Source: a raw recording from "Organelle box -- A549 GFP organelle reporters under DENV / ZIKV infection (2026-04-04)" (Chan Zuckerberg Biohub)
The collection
Live A549 human lung adenocarcinoma cells, each well carrying one GFP-tagged organelle marker, were imaged in 3D every 6 h on a spinning-disk confocal, either uninfected, with dengue virus or with Zika virus, so that organelles can be compared across conditions. With this marker there is one well per condition; fields of one well may overlap and are not independent replicates.

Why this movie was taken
It is one of 9 fields from the dengue well (A5); nobody chose it for what it shows. Left: GFP-tagged PNPLA2, a marker for lipid droplets, as a maximum projection that may not span the cells' whole depth (reduced in size, gamma 0.7, fixed contrast; the brightest parts can saturate). Right: label-free phase, one plane, reconstructed from brightfield. 0.352 µm per pixel. Five frames, at 0, 6, 12, 18 and 24 h after the first; filming began a few hours after virus was added, dose not given. No channel reports which cells are infected. Cells can move, divide or detach unseen between frames. Bleaching, drift and focus are not corrected.

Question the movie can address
Do the PNPLA2 signal, or the number, shape and texture of the cells in phase, change over 24 h in the dengue well, and in which cells?

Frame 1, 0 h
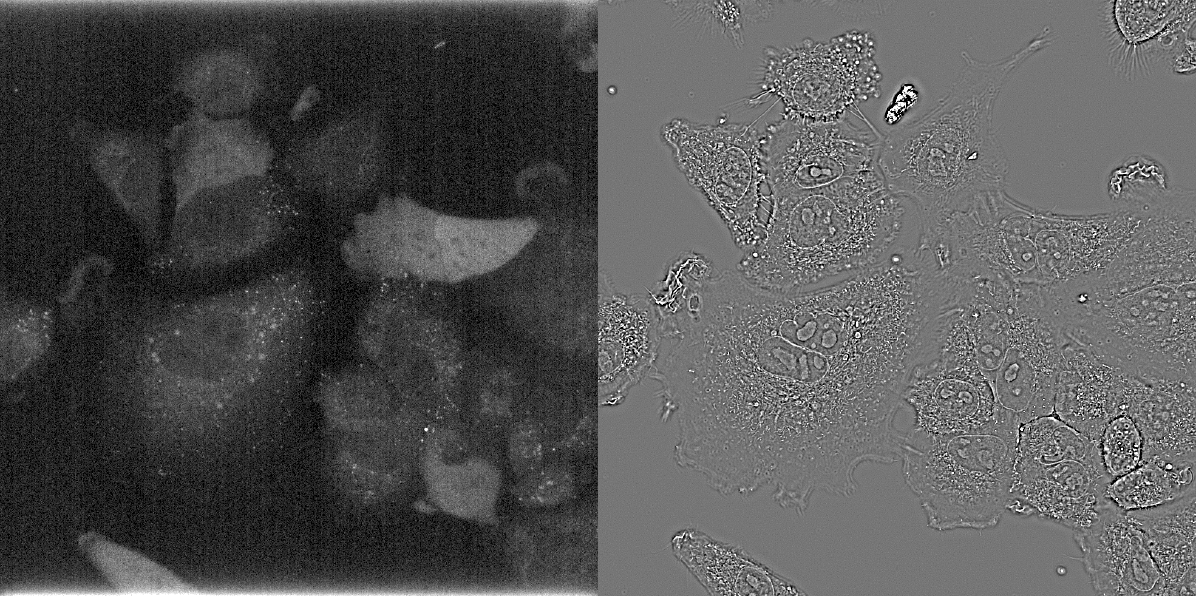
PNPLA2 (adipose triglyceride lipase, ATGL) carries out the first step of lipolysis: at the lipid droplet surface it cuts a fatty acid from stored triglyceride, supplying fuel for mitochondria and building blocks for membranes. In other work tagged ATGL is partly cytoplasmic and rings droplets together with its coactivator ABHD5 and its inhibitor G0S2 (PMC7316345). Dengue is known to use this lipid economy, with capsid binding droplets (PMC2760139) and infection promoting droplet breakdown by lipophagy in some cell types (PMC8175637). The movie asks whether the lipase's distribution or the cells themselves change over 24 h, although nothing here identifies infected cells.

At this first time point the A549 cells differ widely. A very large, spread cell with at least two nuclei carries many PNPLA2 puncta around them, probably lipase-coated droplets, and several neighbours have smaller clusters. A few compact cells instead hold strong, diffuse PNPLA2 with few distinct puncta, suggesting higher reporter expression and a largely soluble pool; small dark spots in the strongest pair line up with nucleoli in phase, so some of the diffuse signal probably lies inside nuclei. Most cells are attached and spread, with clear nuclei and nucleoli, though one at the cluster's edge has a blebbed margin. This variation exists hours after virus addition, so it cannot be assigned to infection.

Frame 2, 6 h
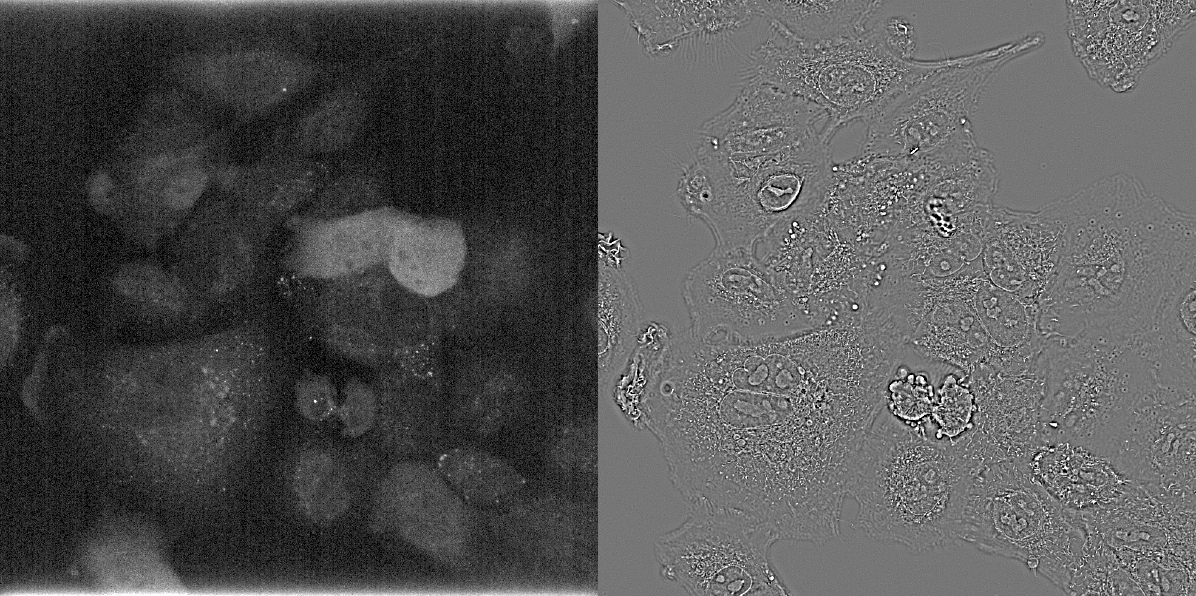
The cells are still dividing and moving in the dengue well. Beside the giant cell, a small rounded pair with rough margins remains joined by a narrow PNPLA2-containing neck, most likely daughters in late cytokinesis. One carries most of the pair's puncta, including some near the neck, so droplets may have been shared unequally. Cortical blebbing is common at this stage and need not mean death.

The giant cell persists, but its PNPLA2 puncta are now concentrated on one side of its nuclei, suggesting that droplets moved or turned over. The strongest pair keeps a diffuse pool. The lower bright cell, if it is the same cell, now appears broader and dimmer; spreading explains only part of this, since its summed PNPLA2 is also lower by roughly a quarter or more. The blebbed cell's place holds a spread cell, possibly the same one recovered.

Two kinds of coarse body have appeared. Cells above the giant contain, or carry along their margins, optically dense round bodies, only some near PNPLA2 puncta; these could be droplets or surface blebs. A dim cell against the strongest pair instead holds a tight cluster of dark-cored bodies that look like vacuoles. None of this identifies infection.

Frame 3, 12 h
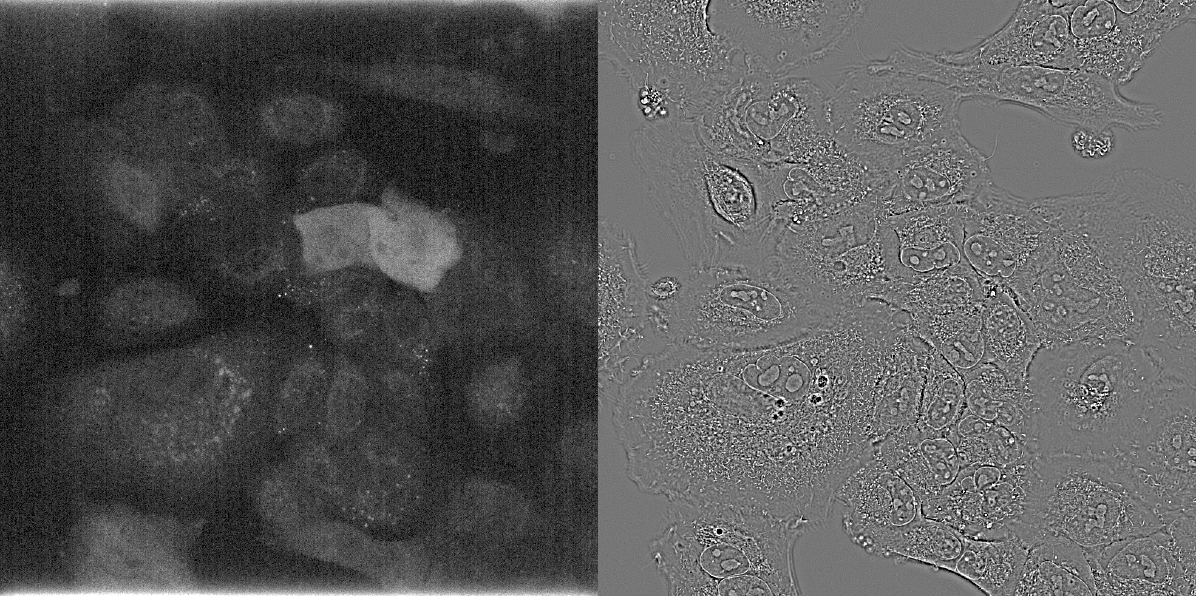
The daughter cells have probably finished separating and re-spread: two narrow, flattened cells with clear nuclei now lie side by side where the rounded pair was joined, which supports cytokinesis over death. The bright puncta of the pair are mostly gone, with only a few small ones left, so droplets may have been dispersed or consumed. More compact cells now pack the area below, through migration, division or both.

The giant cell still spreads widely, its PNPLA2 puncta now in a clearer arc on the same side of the nuclei. It has also gained several round, dark-cored bodies near the nuclei, the largest about 5 µm across. PNPLA2 curves around that one at nearly twice the brightness of its core, so lipase is excluded from the inside. The dark core suggests a vacuole with droplets pressed against it, while a lipase rim would also fit a large droplet.

The two strongest expressers changed outline yet keep their diffuse PNPLA2, with no visible shift onto droplets. The dense round bodies in the cells above the giant are much less evident, so they were transient or those cells moved; a compact, thick-edged cell sits at the cluster's outer edge. A few small rounded remnants suggest some cell loss, but no field-wide dengue effect is apparent.

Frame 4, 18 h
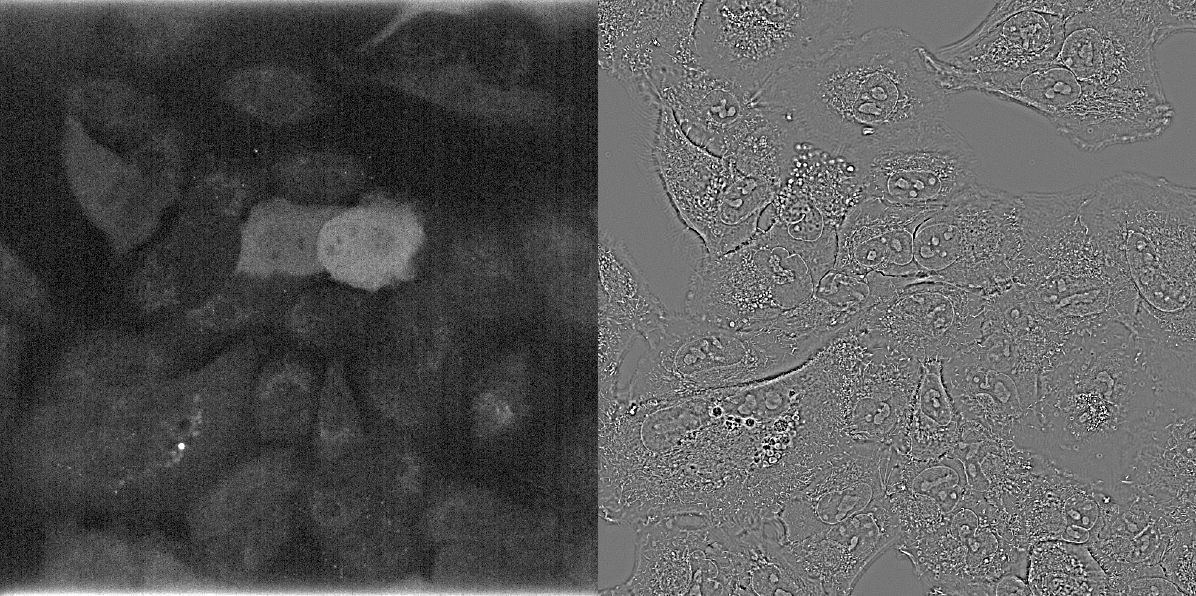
The giant cell has remodelled its storage or degradative compartments most. The few round bodies beside its nuclei have become a crowded cluster, several still dark-cored like vacuoles, while its broad arc of PNPLA2 puncta has shrunk to a few patches and one very bright spot within that cluster. A round dark gap in the PNPLA2 signal coincides with one of these bodies, whose core excludes the lipase; others near the nuclei have almost no PNPLA2 rim. Vacuoles or swollen lysosomes with droplets beside them fit best, though enlarged droplets remain possible; the bright spot could be a heavily coated droplet, an aggregate or autofluorescent material.

Fine puncta are also sparser across the field than at 12 h, consistent with lipolysis or redistribution, though a focus shift could hide them. Another cell above the giant is now packed with round bodies, but these are optically dense rather than dark-cored and some bulge beyond its margin, so they are more likely lipase-poor droplets or blebs than vacuoles.

The strongest expressers remain diffuse, with dark spots still at their nucleoli. The compact cell at the cluster's outer edge has probably re-spread, and most cells look healthy. The changes are cell-specific and cannot be assigned to dengue.

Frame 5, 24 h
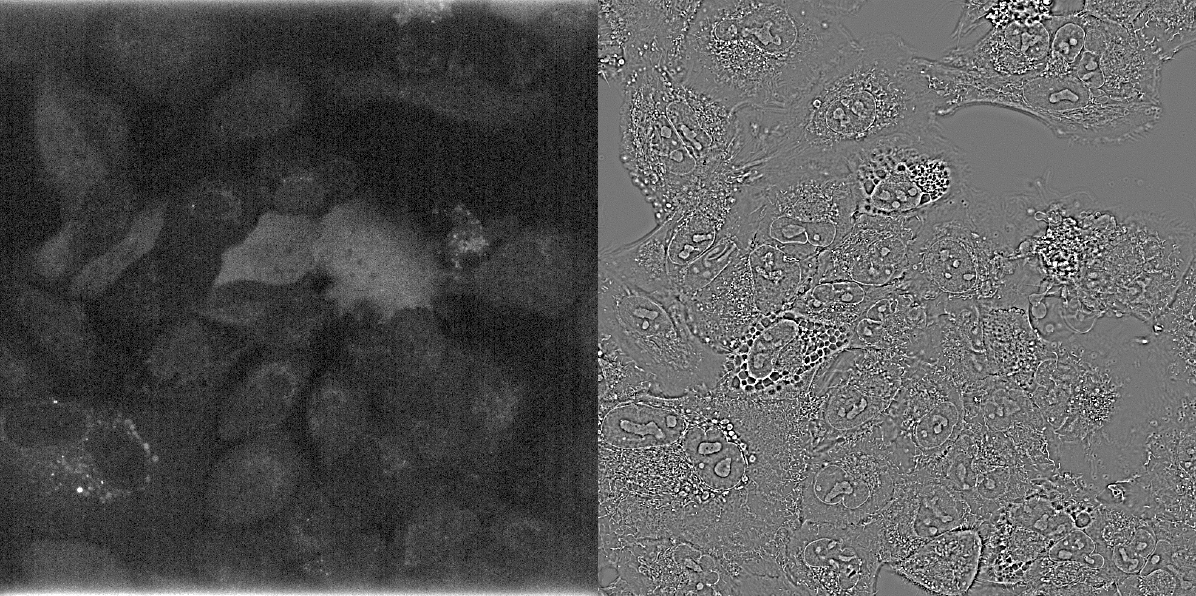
Several cells are now strongly vacuolated, the clearest change of the movie. At least three are packed with dark-cored, thin-walled bodies up to a few micrometres across, pressed together like foam around intact-looking nuclei. One of them, probably the cell with several nucleoli beside the strongest pair, looked ordinary at 18 h, so its vacuoles filled within 6 h. The bodies have little PNPLA2 coating and are darker in phase than the giant's droplets in the same plane, so they are probably fluid-filled, from swollen endosomes, lysosomes or ER. In other work Zika virus causes such vacuolation, linked to dilated ER (PMC7508361). Three uninfected fields filmed the same way show no such cells, while a second dengue field and a Zika field do, which argues against imaging alone.

The giant cell goes the other way: its dark-cored bodies are gone and PNPLA2 puncta again surround one nucleus. A beaded arc coincides with small dense bodies in phase, favouring coated droplets there; the 18 h loss of puncta was reversible, or partly due to focus. A very bright spot is again present.

Two compact, coarse-textured cells or remnants carry granular PNPLA2, probably dying cells or autofluorescent debris. The strongest pair has spread and dimmed but stays diffuse; its summed signal is also down by about a fifth, so thinning is not the whole cause. Most cells still look attached and intact. With one well per condition and no infection marker, the vacuolation fits infection but is not proof of it.

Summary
PNPLA2 (ATGL) starts lipolysis at the droplet surface, so its puncta probably mark lipase-coated droplets, while its diffuse signal reports a largely soluble pool. At 0 h the A549 cells already differed: a giant cell with at least two nuclei and some neighbours carried puncta, whereas a few strong expressers were almost wholly diffuse, and the strongest pair stayed so through 24 h. A pair probably in late cytokinesis at 6 h was followed by two spread cells in that place at 12 h, and cell cover rose from about two thirds of the field to about nine tenths through spreading, division, migration or all three. In the giant cell, puncta gathered on one side of the nuclei (6–12 h), then dwindled to patches and one bright spot as dark-cored bodies crowded nearby (12–18 h). At 24 h those bodies were gone and a beaded arc of PNPLA2 surrounded a nucleus in what is probably the same cell. A small vacuole cluster was already present in another cell at 6 h; at 24 h at least three cells were filled with foam-like vacuoles, and two compact, granular cells or remnants appeared.

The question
Partly answered. Phase texture changes most clearly: strong vacuolation of a few cells at 24 h, arising within 6 h in at least one. Three uninfected fields show no such cells over 24 h, whereas a second dengue field (18–24 h) and a Zika field (24 h) do. That favours infection over imaging or crowding, but it rests on one well per condition and no marker shows which cells are infected. Puncta become fewer: the clearest ones roughly halve over 24 h here and in the second dengue field, against a fall of about a quarter, little change and a slight rise in the three uninfected fields. This is suggestive only, because starting counts, focus and projection depth differ and the Zika field does not decline. The strongest expressers show no visible shift onto droplets. There are a few rounded or granular remnants but no widespread loss.

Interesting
1. Foam-like vacuoles fill some cells but not their neighbours (24 h). They are dark in phase with little PNPLA2 coating, so they are probably swollen endosomes, lysosomes or ER rather than droplets. Zika causes ER-linked vacuolation in other cells (PMC7508361). The vacuolation is clear; its membrane origin and cause are unknown. Neutral-lipid, LAMP1 and ER staining with dengue NS3 or E antibody, in replicate infected and uninfected wells, would separate these.

2. The giant cell holds two kinds of round body. Dark-cored ones exclude PNPLA2 and come and go (12–18 h); small dense ones at 24 h coincide with its PNPLA2 beads and are probably coated droplets. I am confident of the 24 h match, moderately so of cell identity, less so of what the dark-cored bodies are. Frequent z-stacks with a lipid dye and an ATGL inhibitor would test it.

3. The strongest expressers' diffuse signal is dark at nucleoli from 0 h onward, so some GFP probably lies inside nuclei. Excess soluble fusion or cleaved GFP could explain this, making these cells poor droplet reporters. My confidence is moderate, because a projection mixes depths. Single-plane imaging, a GFP immunoblot and oleate loading would test it.

